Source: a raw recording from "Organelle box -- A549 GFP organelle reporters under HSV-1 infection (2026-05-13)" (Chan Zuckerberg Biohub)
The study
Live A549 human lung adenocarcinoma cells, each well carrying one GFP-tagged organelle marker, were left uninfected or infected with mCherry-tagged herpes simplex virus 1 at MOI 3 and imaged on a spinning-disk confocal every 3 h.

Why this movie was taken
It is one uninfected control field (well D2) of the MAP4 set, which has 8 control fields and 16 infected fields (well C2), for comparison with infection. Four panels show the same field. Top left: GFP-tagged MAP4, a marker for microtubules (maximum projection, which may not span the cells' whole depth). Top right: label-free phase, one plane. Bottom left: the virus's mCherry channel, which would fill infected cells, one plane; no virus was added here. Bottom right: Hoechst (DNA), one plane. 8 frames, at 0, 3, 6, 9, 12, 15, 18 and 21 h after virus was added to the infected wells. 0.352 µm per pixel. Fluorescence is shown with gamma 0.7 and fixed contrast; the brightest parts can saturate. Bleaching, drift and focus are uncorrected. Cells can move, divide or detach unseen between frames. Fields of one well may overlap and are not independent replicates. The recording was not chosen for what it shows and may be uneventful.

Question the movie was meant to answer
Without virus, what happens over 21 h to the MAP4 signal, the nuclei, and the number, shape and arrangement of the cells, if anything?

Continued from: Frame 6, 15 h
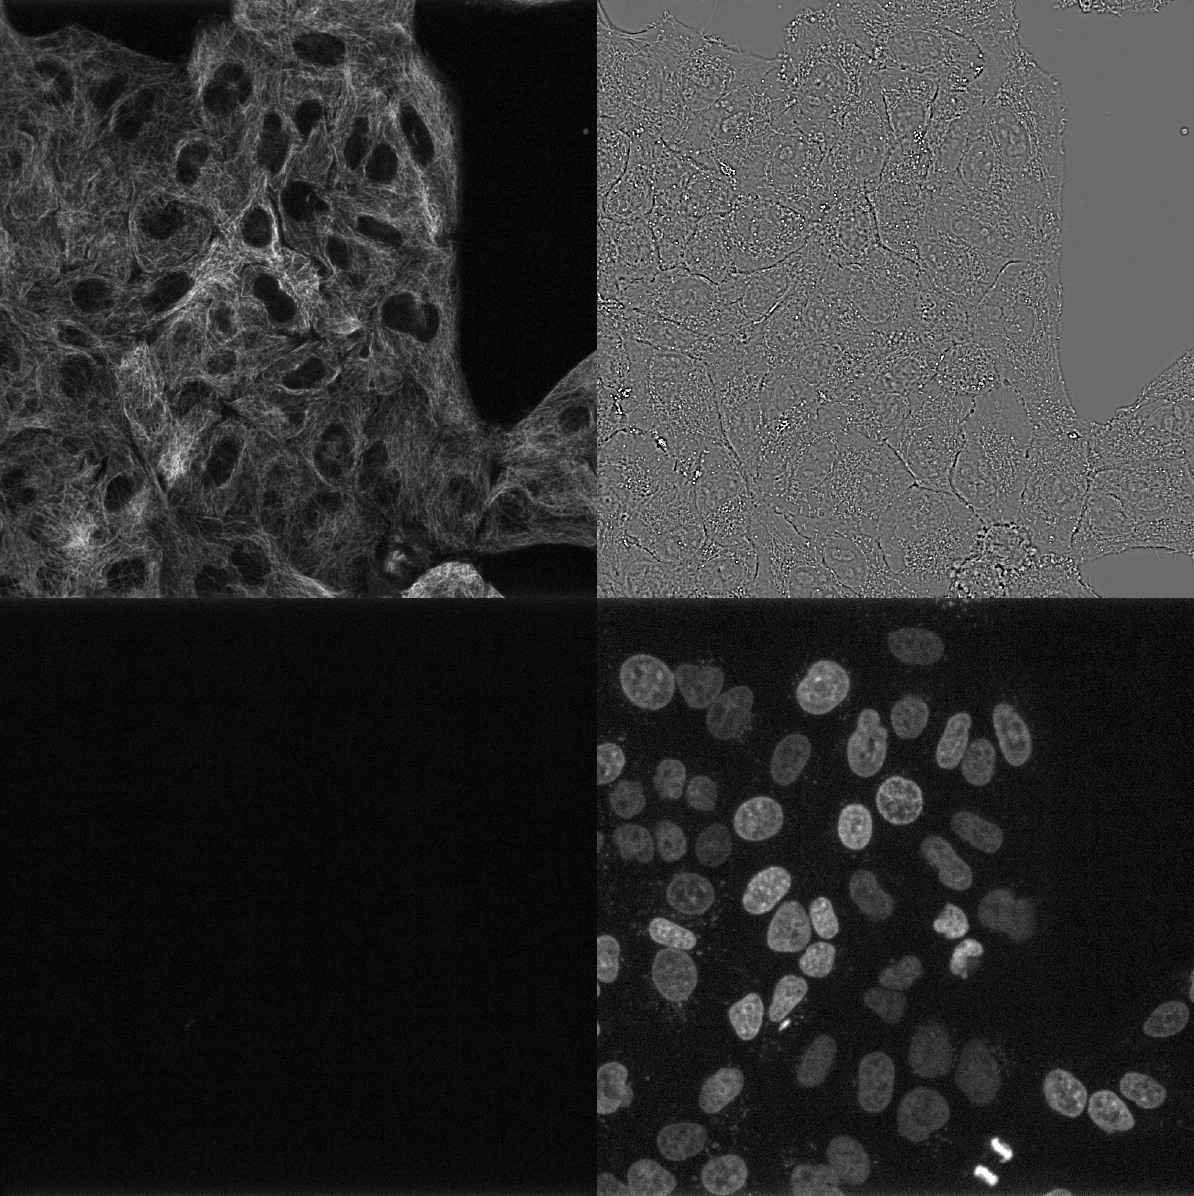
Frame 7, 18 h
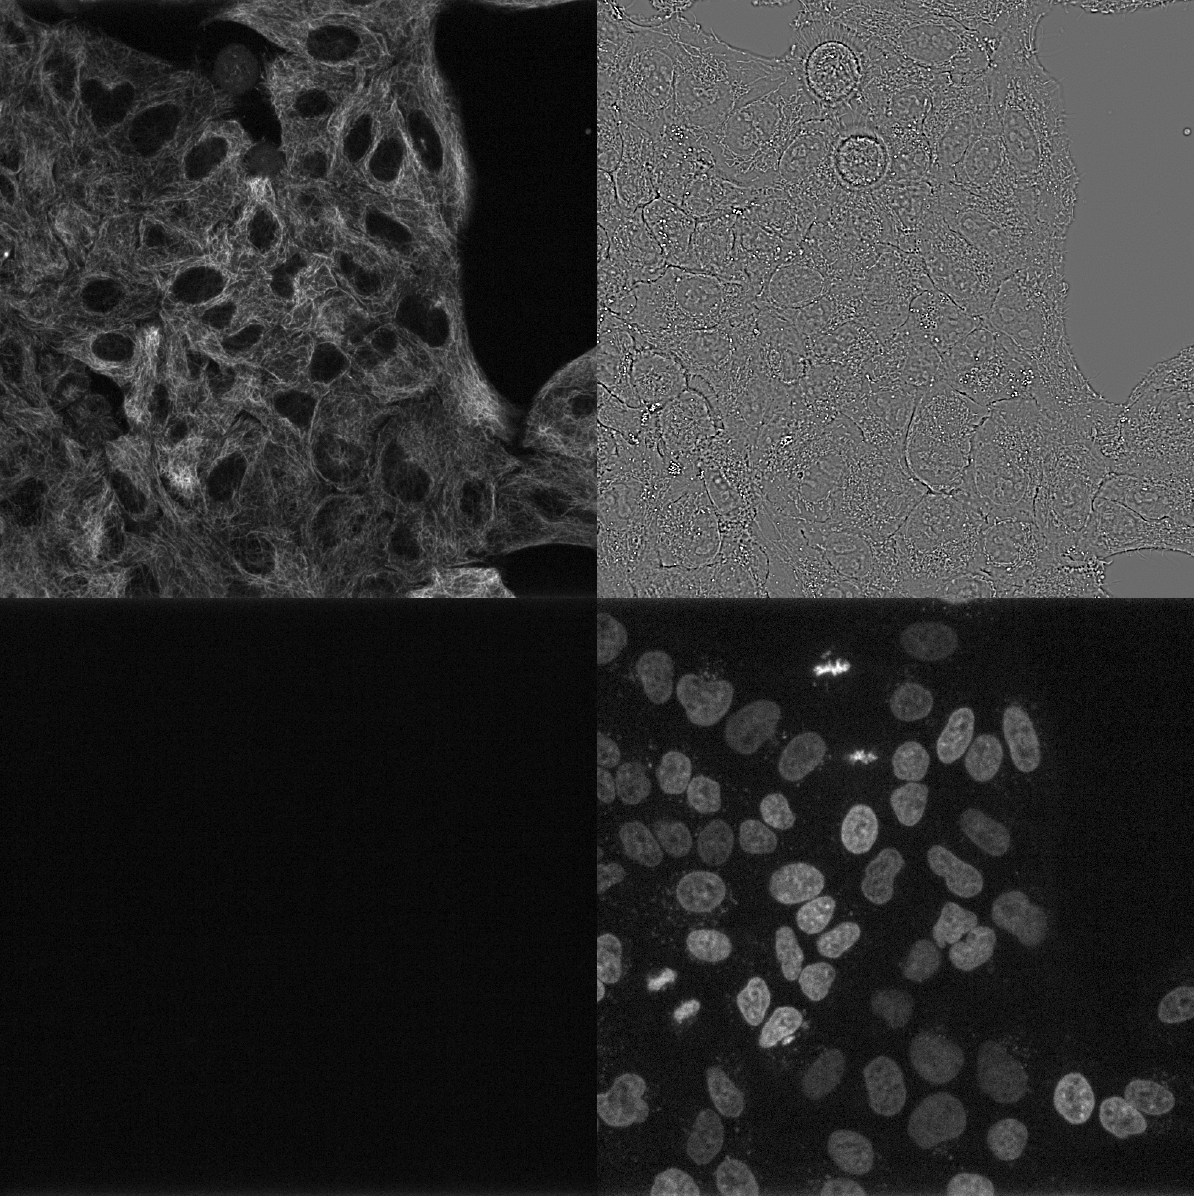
The sheet keeps dividing, with three divisions caught at two stages. Two large nuclei near the upper edge have become metaphase-like plates in rounded, phase-refractile cells, where MAP4 is diffuse and about half as bright as in neighbouring cells. Rounded cells at 0, 6 and 9 h also lost their interphase filaments and dimmed, which fits reduced lattice binding, though thickness beyond the projected depth still contributes. Beside these cells MAP4-free gaps open, probably because rounding pulled in their spread footprints.

Toward the left, a single nucleus has become two condensed chromatid sets about 14 µm apart in two rounded bodies that have already parted, consistent with telophase. MAP4 there is dim overall, but filaments and a brighter patch are visible around the sets, so the daughters appear to be recovering microtubule-bound MAP4.

The coarse-chromatin nucleus flagged at 15 h is replaced by a smaller pair, supporting that it was preparing to divide; another mid-sheet nucleus has also become a pair. The earlier telophase daughters have decondensed and flattened, and the lower-margin anaphase cell has probably finished. Nuclei now slightly exceed five dozen. MAP4 bundles align along the concave right margin, which advances only modestly. No cell fills with mCherry.

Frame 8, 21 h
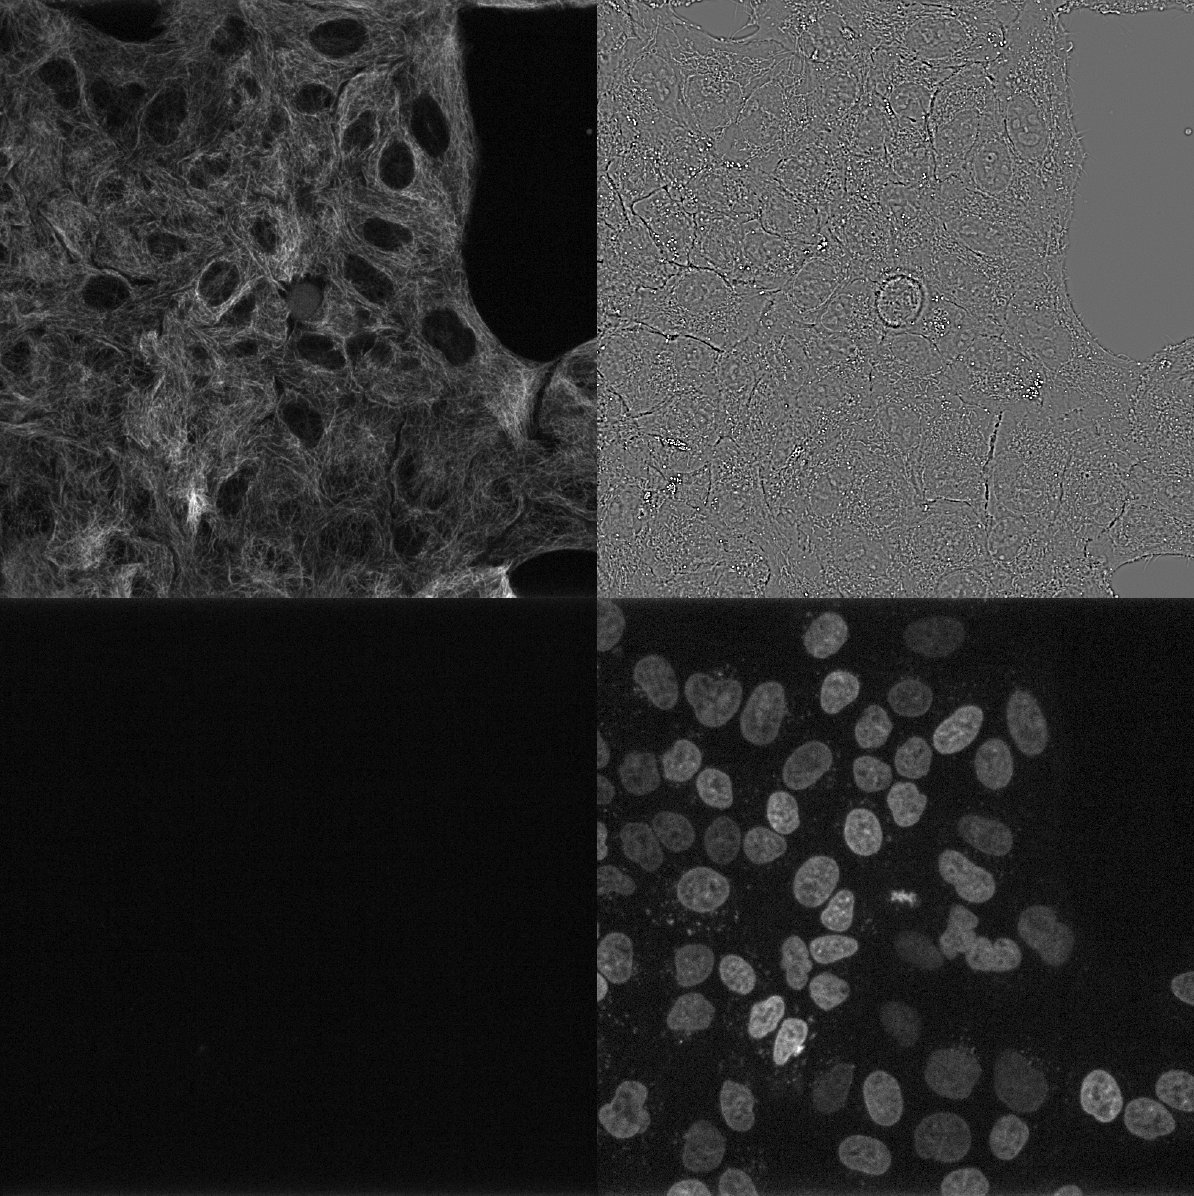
The sheet is completing the divisions seen at 18 h and closing over the space they left. Each upper metaphase plate is replaced by two decondensed nuclei, and two interphase nuclei occupy the site of the left-hand division; these pairs are almost certainly the daughters. MAP4 filaments refill the gaps around them, so the daughters probably respread and rebuilt interphase arrays within 3 h.

Only one clear mitosis remains: a mid-sheet bean-shaped nucleus has become a metaphase-like plate in a rounded cell with diffuse MAP4. This recurrence again supports loss of lattice binding in mitosis, with cell height contributing.

The straight part of the right margin advances only about 4 µm or less, while the floor of the notch fills by roughly 15 µm, where MAP4 bundles converge against the neighbouring island. Nuclear shadows fade lower in the sheet, perhaps because the projection lies nearer the base.

Over 21 h, nuclei rise from about 40 to the upper sixties, through division plus some migration. Interphase MAP4 networks persist, and no cell fills with mCherry: without virus, the sheet grows and packs while only mitosis clearly dismantles its microtubule arrays.

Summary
A549 cells hold together as an epithelial sheet. Microtubules organise each interphase cell and are rebuilt into a spindle at division; MAP4 is known to bind and stabilise them.

In this uninfected field, the cells grew, divided and spread. At 0 h, about 40 nuclei lay in a sheet and islands, with one metaphase cell. By 6 h the main cleft had closed. It was already partly bridged at 0 h by thin lamellae that phase shows better than MAP4. By 9 h the isolated cells had joined the sheet, and the right-hand notch kept filling to 21 h. Cell cover in phase rose steadily from about 66% to 88% of the field.

Mitotic cells appeared at every time except 3 h, with up to three at 9 h and 18 h, too few to show synchrony. Rounded metaphase cells lost interphase filaments and held mostly dim, diffuse MAP4, with spindle-like filaments still visible in both at 6 h. Anaphase and telophase cells at 9, 12 and 15 h concentrated MAP4 between the chromatid sets. Mitotic sites later usually held interphase nuclei amid restored networks. By 21 h nuclei numbered in the upper sixties.

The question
Without virus, nuclei increased about 1.7-fold, and the cells spread into free space and packed into a nearly continuous sheet. Three other control fields of the same well rose about 1.6- to 2.1-fold. Interphase MAP4 stayed filamentous, and only mitosis clearly dismantled the arrays. From 3 to 21 h mean MAP4 brightness over the cells fell by about a fifth, and by about 15% in the sibling controls; a mild decline that bleaching, focus or thinner spreading could explain. Hoechst brightness roughly halved, probably from bleaching, dye loss or focus rather than nuclear change. Nuclei stayed intact apart from mitosis, and several remained lobed. No cell filled with mCherry; the faint specks were probably autofluorescent debris.

The movie answers this clearly for growth and arrangement (0, 6, 12 and 21 h) and for mitotic MAP4 change (6, 9, 15, 18 and 21 h). It answers only partly for MAP4 amount and nuclear exclusion: nuclear shadows filled between 0 and 3 h here and in two of three sibling fields, which points to a changed projection plane. Migration inflates the count, parentage across 3 h gaps is inferred, and fields of one well are not independent replicates.

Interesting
1. MAP4 looks largely diffuse in metaphase, though faint spindle filaments remain at 6 h, but is concentrated between separating chromatid sets at 9 and 15 h. Mitotic phosphorylation is known to lower MAP4's microtubule affinity [PMC7479186], so MAP4 may partly detach and then rebind as Cdk1 activity falls. I am confident of the pattern but not the cause, since cell height and microtubule bundling also matter. Minute-scale full-depth imaging with a tubulin label, plus FRAP and Cdk1-site mutants, would test it.

2. Two irregular, compact, probable sister nuclei at 15 h seem to correspond, through a lobed pair in the same place at 18 h, to two lobed nuclei at 21 h. Lobing may arise as the envelope reforms after division, through chromosome missegregation or lamina defects. Confidence is low to moderate, because overlap and lost identity could mislead. Frequent 3D tracking with lamin and histone labels would test it.

3. The straight part of the right margin moved little while the concave notch filled, its floor by roughly 15 µm between 18 and 21 h, with MAP4 bundles aligned along its rim. In other epithelia concave edges close by purse-string-like movement and convex edges by crawling [PMC12527913], so curvature may drive a contractile closure that microtubules follow. The shape change is clear but the mechanism is a guess. Actin and myosin imaging, laser cuts of the rim and patterned gaps would test it.

